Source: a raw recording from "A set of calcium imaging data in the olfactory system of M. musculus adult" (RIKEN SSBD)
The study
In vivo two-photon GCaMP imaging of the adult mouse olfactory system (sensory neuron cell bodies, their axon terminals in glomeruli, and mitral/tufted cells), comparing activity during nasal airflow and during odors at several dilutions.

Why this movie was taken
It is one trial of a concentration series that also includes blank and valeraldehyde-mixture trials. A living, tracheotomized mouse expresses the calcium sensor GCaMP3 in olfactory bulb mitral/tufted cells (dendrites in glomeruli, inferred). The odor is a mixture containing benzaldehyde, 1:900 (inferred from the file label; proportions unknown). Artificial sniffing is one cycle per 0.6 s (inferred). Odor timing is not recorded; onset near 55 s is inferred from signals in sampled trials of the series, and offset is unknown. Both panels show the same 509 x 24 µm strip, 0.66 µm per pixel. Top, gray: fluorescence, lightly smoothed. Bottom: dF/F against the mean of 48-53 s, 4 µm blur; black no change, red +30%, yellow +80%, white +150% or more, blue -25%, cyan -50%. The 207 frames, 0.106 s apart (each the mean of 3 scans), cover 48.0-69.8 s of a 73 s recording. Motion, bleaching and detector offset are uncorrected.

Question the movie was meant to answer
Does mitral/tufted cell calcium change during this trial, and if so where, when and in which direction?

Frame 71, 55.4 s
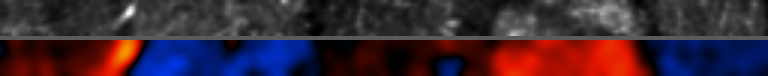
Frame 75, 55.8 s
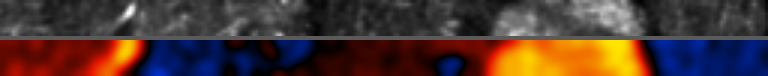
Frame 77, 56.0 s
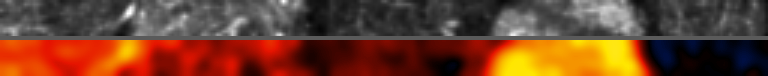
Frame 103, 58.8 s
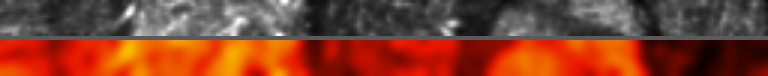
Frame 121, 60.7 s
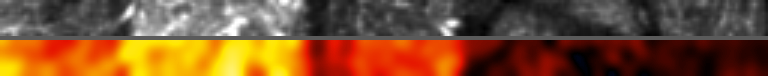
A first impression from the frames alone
The first and strongest early responder fades during odor, then rebounds as odor probably ends. Seen: the pair reaches about +75% at 56.3-56.9 s, then loses amplitude sniff by sniff to a trough near +8% at 60.7 s, with a dark core near baseline. From 61.5 s it climbs again to peaks of +42-45% by 62.2-63.5 s, just as the large glomerulus collapses. A response that grows when the stimulus probably stops is not passive decay. Inference: odor-recruited inhibition or depolarization block and adaptation at high concentration is lifted as concentration falls, so lingering odor becomes effective again. The prior notes report that a ninefold weaker mixture drives the pair harder without fading, which fits a non-monotonic dose response. The pair's recovery mirrors the large glomerulus's loss, so direct release from that neighbour's inhibition is a second, untested possibility.

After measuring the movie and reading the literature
Early odor response fades, then rebounds at offset
In one recording from one mouse, one spot in the brain's smell centre responded at once to a strong odor, lost about four-fifths of that response over five seconds of sniffing, and partly recovered within two sniffs when the odor probably ended; a ninefold weaker odor, tested once, drove the same spot without fading.

Limits first: this is one glomerulus in one trial of one mouse. No repeat at this dilution, odor measurement, valve record or terminal imaging was available, so the cause is untested.

What is seen is clear. A glomerulus right of centre responds first and strongly to a benzaldehyde mixture at 1:900, reaching sniff peaks of 78%. After that, 8 of 8 successive peaks and 9 of 9 troughs fall; cycle means drop from 68% to 14% by 61.0 s. From about 61.5 s it climbs back to means near 34%. All 16 of 16 small blocks within it do the same, and the gray panel gives the same order whatever detector offset is assumed. Motion, display and frame averaging cannot produce it.

Two features sharpen it. Sniff modulation hardly changes (about 12, 9, 12%) while the underlying level collapses, so mitral/tufted cells are not wholly silenced by overexcitation. The rebound belongs to a wider event: the large left glomerulus breaks rhythm at 61.23 s, the far-right one rises from 61.3 s, and the pair follows at 61.55 s. Two glomeruli also change at about 61.3-61.65 s at 1:8100, suggesting odor offset. Clear drops in the valeraldehyde trials come about 0.6 s later, so timing is uncertain by a sniff.

At 1:8100 the same glomerulus rises to the display limit without fading and outlasts the odor. That trial starts from a lower baseline with almost no sniff modulation, which inflates the percentage and shows a different state; absolute fluorescence is still higher, 0.747 against 0.598. The dose contrast therefore rests on one trial per dilution.

The reader's broad idea, restraint at high concentration that lifts as odor falls, is reasonable. Its second idea, release from the large neighbour, weakened under test. Their levels mirror each other (r=-0.97), but cycle-to-cycle changes do not (r=-0.08, seven differences), and in 2 of 2 valeraldehyde trials the neighbour's fall brings no fast rebound. Those trials may lack drive to the pair, so the idea is not excluded. Peripheral adaptation or antagonism is at least as plausible.

The nearest known result is that glutamate input to mitral/tufted cells becomes adapting at higher concentration (PMC8059884). Non-monotonic glomeruli (PMC11908152) and OFF responses (PMC13066794) are also known. What I did not find is the combination in one response of fade, spared rhythm and fast rebound, and the unread source paper may plot it. Deciding test: repeated 1:900 trials with an odor sensor and terminal imaging of the same glomerulus.

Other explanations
1. Direct inhibition by the large left glomerulus, lifted by its collapse: about 8% as sole cause. For: levels anticorrelate, r=-0.97 over the fade, -0.92 with one extra cycle; its collapse precedes the rebound by about 0.3 s. Against: cycle-to-cycle changes do not covary (r=-0.08, n=7 differences, low power), so the level correlation is two opposite ramps. At Val 1:8100 it is driven harder (116-124%) and collapses, yet the pair only creeps from -17 to -5% over 7 s; at Val 1:100 it falls from 108 to about 38% and the pair stays at -27%. Neither Val trial has known benzaldehyde drive, so this is not decisive.
2. Purely peripheral: sensory-neuron adaptation, spike failure at high drive, or antagonism by a mixture component that washes out: about 35% (overlaps the main account). For: glutamate input to mitral/tufted cells can become strongly adapting at higher concentration (PMC8059884). Against: nothing presynaptic measured here. Complete mitral/tufted depolarization block is unlikely, since modulation stays at 9-12%.
3. Bulb-intrinsic OFF response without lingering odor: about 15%. For: known OFF responses (PMC13066794). Against: the pair is excited both during and after odor.
4. Drooping odor delivery: about 5%. Against: large left and middle regions grow during the fade (+6.8, +4.1%/s).
5. State drift between trials producing the dilution contrast: about 15% for that contrast; it cannot explain the within-trial rebound timing.
6. Motion, focus, bleaching, display: <2%.

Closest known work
NEAREST: PMC8059884 (opened): glutamate onto mitral/tufted dendrites. Same: steady sniff responses at low concentration become strongly adapting at higher concentration. Differs: input, not output; no rebound in the passages read. It argues for a presynaptic origin.
PMC11908152 (opened): mitral/tufted glomeruli in awake mice, benzaldehyde among odors. Same: sensitive glomeruli respond less at higher concentration, attributed to inhibition. Differs: it says the decrease is not rapid adaptation, whereas here a large first response fades over 5 s; no offset rebound in the passages read.
PMC13066794 (opened): mouse glomerular OFF responses anticorrelated with ON, including rebound after suppression; concentration dependence and mixtures stated untested.
PMC6397952 (opened): some mitral/tufted cells signal a downward concentration step; twofold steps, spikes.
PMC4585128 (opened): habituation after 30 s odor lasts minutes and is peripheral; no fast recovery.
PMC7335155 (opened): antagonism in sensory neurons; no offset rebound found.
PMC13116878 (opened): reference only.
LEFT AS NEW: only the combination in one glomerulus and trial of fade, spared sniff rhythm and sub-second rebound.

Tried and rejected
Motion/focus: rejected for Bz900; the Val 1:100 movie does shift up to 1.5 px, so its small changes are less secure. Duplicate frames: none. Clipping: none in this trial's pair; 16% of pair values clip at 1:8100 over the movie, so a small fade above +150% there could be hidden in dF/F; the gray panel (0.11% of pair pixels at maximum) shows 0.663-0.747 during and after odor.
Raw-data projection: each frame averages 3 scans (0.106 s, about 5.7 frames per sniff), too short to make a 5 s fade. The 4 um blur can soften borders but the 16 blocks agree. The 48.0-69.8 s excerpt hides earlier and later activity, so carry-over from earlier odor is unknown.
Spill-over: the tissue between the glomeruli also fades (16 -> 8%) but does not rebound (2-3%), and its modulation is 1-2%, so the pair's spared rhythm is not diffuse background. The pair's sniff phase (about 300 deg) differs from the large glomerulus's (about 170 deg).
First sinusoid fit used a wrong sniff period, redone. Opening an unlisted trial was refused.

